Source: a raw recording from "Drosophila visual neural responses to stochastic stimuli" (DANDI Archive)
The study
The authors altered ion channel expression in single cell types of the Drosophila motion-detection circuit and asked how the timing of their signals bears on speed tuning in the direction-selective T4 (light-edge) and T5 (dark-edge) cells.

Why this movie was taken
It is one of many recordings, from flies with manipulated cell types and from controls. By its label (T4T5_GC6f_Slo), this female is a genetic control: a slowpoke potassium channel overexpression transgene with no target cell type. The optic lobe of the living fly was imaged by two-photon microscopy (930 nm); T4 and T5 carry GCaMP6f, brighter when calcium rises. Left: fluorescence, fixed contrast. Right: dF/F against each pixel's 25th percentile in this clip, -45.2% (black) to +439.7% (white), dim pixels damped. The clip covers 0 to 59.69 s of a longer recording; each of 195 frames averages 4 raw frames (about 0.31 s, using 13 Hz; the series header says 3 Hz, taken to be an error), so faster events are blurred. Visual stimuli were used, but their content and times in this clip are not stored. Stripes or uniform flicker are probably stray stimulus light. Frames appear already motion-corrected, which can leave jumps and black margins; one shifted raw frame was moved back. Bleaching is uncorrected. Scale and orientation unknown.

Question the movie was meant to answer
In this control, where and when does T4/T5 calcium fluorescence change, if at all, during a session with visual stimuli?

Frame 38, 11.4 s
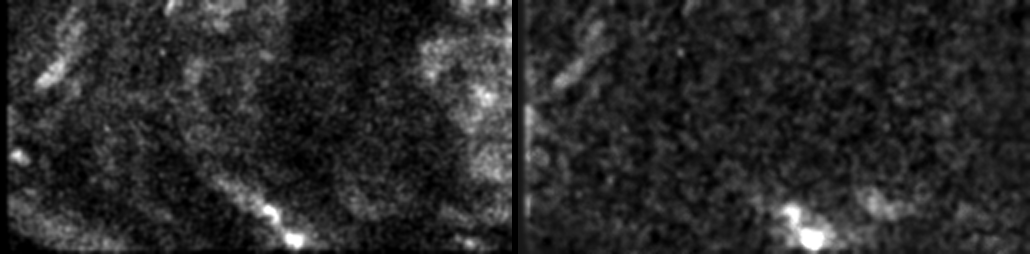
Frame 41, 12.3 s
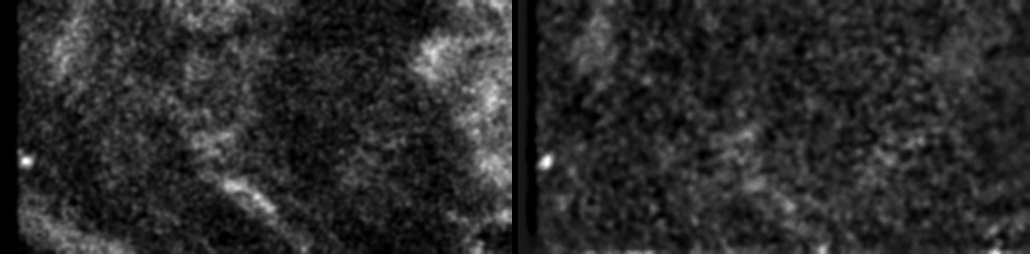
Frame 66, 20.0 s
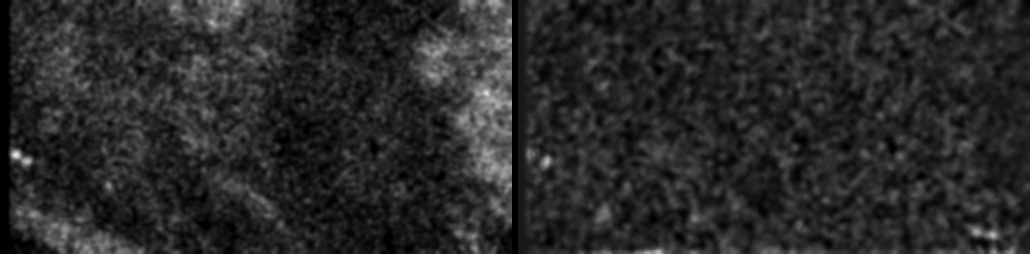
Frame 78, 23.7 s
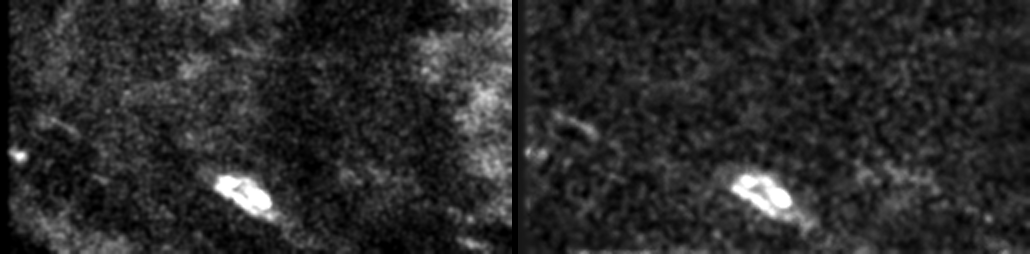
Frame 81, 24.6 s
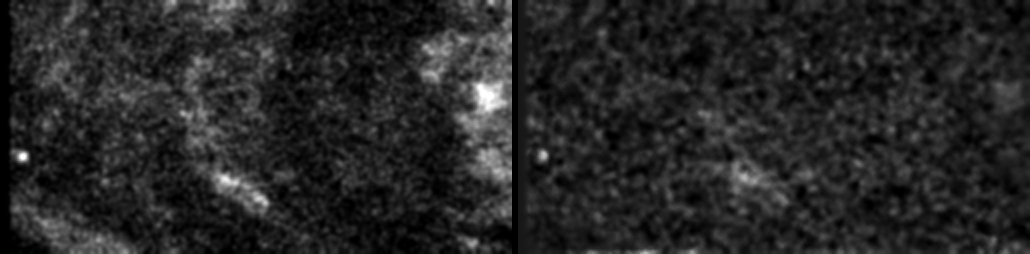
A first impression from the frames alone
Opposite activation orders seem to run on two parallel strands, not back and forth along one. Seen: at 11.1-11.7 s and 59.1-59.7 s the border bead lights first, then the strand that is normally visible at rest. At 34.8-35.4 s the order reverses, but the active strand then lies beside the resting one, which is still visible with little dF/F. The border bead is at nearly the same site each time. Known from other work: neighbouring lobula plate layers receive T4/T5 axons with different, partly opposite, preferred directions. Inference: the two strands could be adjacent direction layers, each driven when an edge sweeps its own way, so both the strand and the order change together. The notes suggested layers as one option but did not tie each order to its own strand. Main rival: averaging displaced raw frames makes two copies of one strand, and the copy on normally dim pixels looks active.

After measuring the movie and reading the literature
Neighbouring motion layers light in opposite orders
In this fly's visual brain two neighbouring strands light up along their length in opposite orders at different times, probably because they are adjacent layers of cells tuned to opposite directions of motion, an arrangement already known.

What cannot be tested comes first: the stimulus is not stored and the unaveraged raw frames are not available, so the cause is inferred from timing and place.

T4 and T5 axons end in four lobula plate layers, each tuned to one direction of motion, with neighbouring layers opposed (review opened). The first reader proposed that two strands in this movie are such neighbours. After registration on landmarks there are two strands about 31 display pixels apart, the second faintly visible at rest. Five sweeps occur. Three are on the resting strand (11-12 s, 23-24 s, 59-60 s), all starting near the border. Two are on the other strand (34-35 s, and a patchier one near 46 s), both starting at the top.

Masks for the strands were drawn from two epochs, and the other three were held out. The resting strand answered in 10 of 11 bins in each of its two held-out epochs and in none in the opposite one. The other strand answered in 8 of 13 bins in its own held-out epoch, though with weak order (rho 0.52), and in 0 and 1 of 13 in the others. Quiet windows gave none.

Averaging of displaced frames is an unlikely cause. The resting strand keeps its brightness while the second exceeds it, landmarks are not doubled, and residual shifts are far smaller than the strand spacing. Averaging does blur the timing to about 0.3 s.

One correction: the border bead lies in line with the resting strand but fires with sweeps of both kinds, so its layer is uncertain.

In 4 of 5 other flies neighbouring zones show opposite orders at almost the same times, suggesting a shared stimulus schedule. But strict separation holds in only one of the five (rec_15982841) and nearly in a second (rec_15982547). In rec_15982677 and rec_15982888 a zone's weaker response follows the other order too, as partial selectivity, blur or mixed layers would give. rec_15982751 shows no clear split. So the general statement is that order follows the epoch and each zone prefers one epoch; one strand, one order is supported for this clip.

The four positive flies include controls and Mi1-slowpoke flies, so nothing here points to genotype. The source paper could not be opened. The nearest paper opened (PMC7069908) already states that adjacent layers represent opposite directions, and sequential lighting is what a retinotopic map gives. The finding is real in the pixels and ordinary in its biology.

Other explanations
1. Displaced raw frames averaged into a copy of one strand (about 2%). Against: at frame 114 A keeps its resting brightness (82 vs median 80) while B reaches 97; landmarks are not doubled at four strand-like offsets (|z|<=1.1); residual shifts of a few px cannot span 31 px; B is faintly visible at rest. The decisive raw-frame test could not be run.
2. One strand moving in position or focus (about 2%). Against: both strands appear in the same frames, and B's sweep progresses over 4-5 frames.
3. Strands chosen by position, speed or edge polarity of the stimulus rather than direction (about 10%). For: the stimulus is unknown, and exclusivity fails partly in other flies. Against: the order itself reverses, and published work finds T4 and T5 alike in layers sorted by direction.
4. Noise or spontaneous waves (about 1%). Against: shared timing in 4 other flies, and quiet windows with 0 responding bins in all movies except 1 of 11 in one window of one movie.

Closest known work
PMC7069908 (opened, passages), nearest: review of Maisak et al. 2013 and Mauss et al.; each lobula plate layer has one cardinal direction and 'adjacent layers represent opposite directions of motion'. Same: neighbouring layers with opposite preference. Differs: the passages read describe which layer responds, not the order of lighting along it. Left as new: only a single-clip view of that order, which is expected from a retinotopic map.
PMC5047565 (opened, passages): calcium maps of T4/T5 terminals in sublayers for each cardinal direction. Differs: gratings, no sweep order in the passages read.
PMC13211874 (opened, passages): T4/T5 terminals selected with moving edges and analysed by layer. Differs: cell-averaged responses.
PMC5582866 (abstract only): four subtypes tuned to cardinal directions.

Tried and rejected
First registration locked horizontally at zero, replaced by normalised landmark matching. A common-axis fit over broad boxes gave mixed results (rec_15982547 E3 rho +0.27, rec_15982888 E1 rho -0.29, rec_15982751 E1 +0.45 and E3 +0.09); fitting each zone on its own axis is post hoc. Overlapping boxes in a check were replaced by disjoint masks. The E5 window in the other flies mixes events or is cut by the clip end and is not used as support (for example rho +0.27 on zone A of rec_15982547).

